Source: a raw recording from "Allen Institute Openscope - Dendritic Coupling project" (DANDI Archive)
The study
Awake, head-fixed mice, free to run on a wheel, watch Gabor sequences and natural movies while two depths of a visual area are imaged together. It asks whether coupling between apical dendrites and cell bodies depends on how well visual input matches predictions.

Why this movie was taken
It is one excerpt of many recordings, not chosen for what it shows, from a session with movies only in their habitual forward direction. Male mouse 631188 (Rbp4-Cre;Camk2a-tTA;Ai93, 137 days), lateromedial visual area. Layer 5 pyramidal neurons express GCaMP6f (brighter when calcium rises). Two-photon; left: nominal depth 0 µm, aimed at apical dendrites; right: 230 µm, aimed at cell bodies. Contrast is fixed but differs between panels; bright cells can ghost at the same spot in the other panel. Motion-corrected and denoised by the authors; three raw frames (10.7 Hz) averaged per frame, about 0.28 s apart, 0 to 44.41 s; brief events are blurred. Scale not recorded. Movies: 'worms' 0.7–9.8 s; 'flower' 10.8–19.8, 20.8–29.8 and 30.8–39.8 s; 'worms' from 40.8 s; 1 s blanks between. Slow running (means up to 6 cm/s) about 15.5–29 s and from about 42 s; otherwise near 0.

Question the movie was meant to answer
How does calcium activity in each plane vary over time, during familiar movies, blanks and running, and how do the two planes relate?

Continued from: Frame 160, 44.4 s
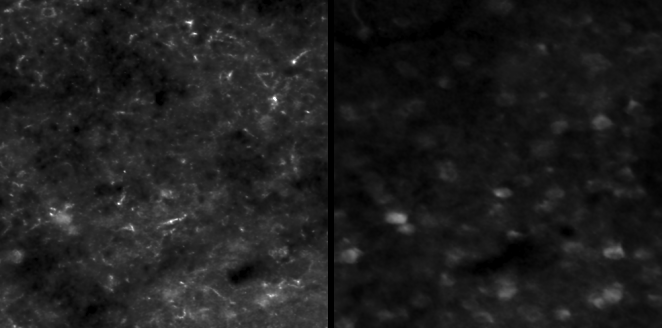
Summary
Layer 5 pyramidal neurons receive feedback input on their superficial tufts and send output from their cell bodies; spikes and dendritic events can bring calcium into both. Here activity stayed mostly sparse and was passed between cells, most probably firing short bursts. Clear flares filled radiating dendrites, which faded before the soma (0.8–5.6, 17.9–19.6 s). A wave ran from about 14 to 19 s, overlapping activity followed at 26–29.5 s, and another cluster came at 36.6 s. The same small group, at the vessel's end, beside the dark gap, above and at the edge, fired around the end of every 'flower' showing (20.1, 30.2, 40.2 s) but not when 'worms' ended. The brightest neuron, the upper cell of the touching pair, flared from 0.3, 15.6, 20.4–20.9, 29.0 and 40.8 s, with slow declines between. Two superficial segments, probably its tuft, flared with it at 15.6 and 29.0 s only. Other segments also repeatedly followed particular cells and usually faded first. Running accompanied some busy periods, but activity also fell during running and rose without it.

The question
Partly. Both planes varied mainly as brief local events, during films, blanks and both running states. A faint plane-wide rise of the superficial signal also came around each 'flower' ending and could be tuft calcium or screen light. Cell bodies tended to repeat their timing across the three 'flower' showings more than misaligned showings did: cells recurred about 0.8, 2.5 and 5.5–6 s in and at the end, with variable size, and with or without running. This favours film content over running, though three showings are few. Superficial segments outside ghosts showed such repetition clearly only around the endings. Tuft–soma pairing looks best where the same segment recurs with the same cell: the edge cell at 14.5, 23.5 and 25.7 s, the cell below the vessel at 17.0, 21.5 and 22.6 s, and the brightest neuron. Other segments lacked partners. No branch was traced, ghosts remain, and 0.28 s frames cannot order events. All films ran forward, so prediction was not tested.

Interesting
1. The brightest neuron stays bright for many seconds after each strong flare, partly because its peaks exceed the display range. Prolonged firing, calcium buffering by the indicator or slow clearance could explain the rest. The slow decline is clear, its cause uncertain. Targeted electrical recording with imaging would separate these.

2. Its candidate tuft segments joined two bursts but not those near 0.8, 20.9 and 41.1 s, while some other segments flared without a visible soma (17.3–17.6, 27.9, 30.7–31.0 s). In V1, about 40% of somatic events fade before the tuft, but almost all tuft events reach the soma [PMC6974354], so the lone segments may belong to cells outside the deep plane, or be local events. I am fairly sure of the mismatch, not of its cause. Sparse labelling with traced neurons, then locally blocking NMDA receptors in the tuft, would test this.

3. The 'flower'-ending group fires within about half a second of offset all three times, and its edge cell once began before the blank. Closing scenes or screen offset could drive it. I am confident that the same cells recur, less so of the trigger. Trimming the film and varying the blank over many repeats would distinguish these.

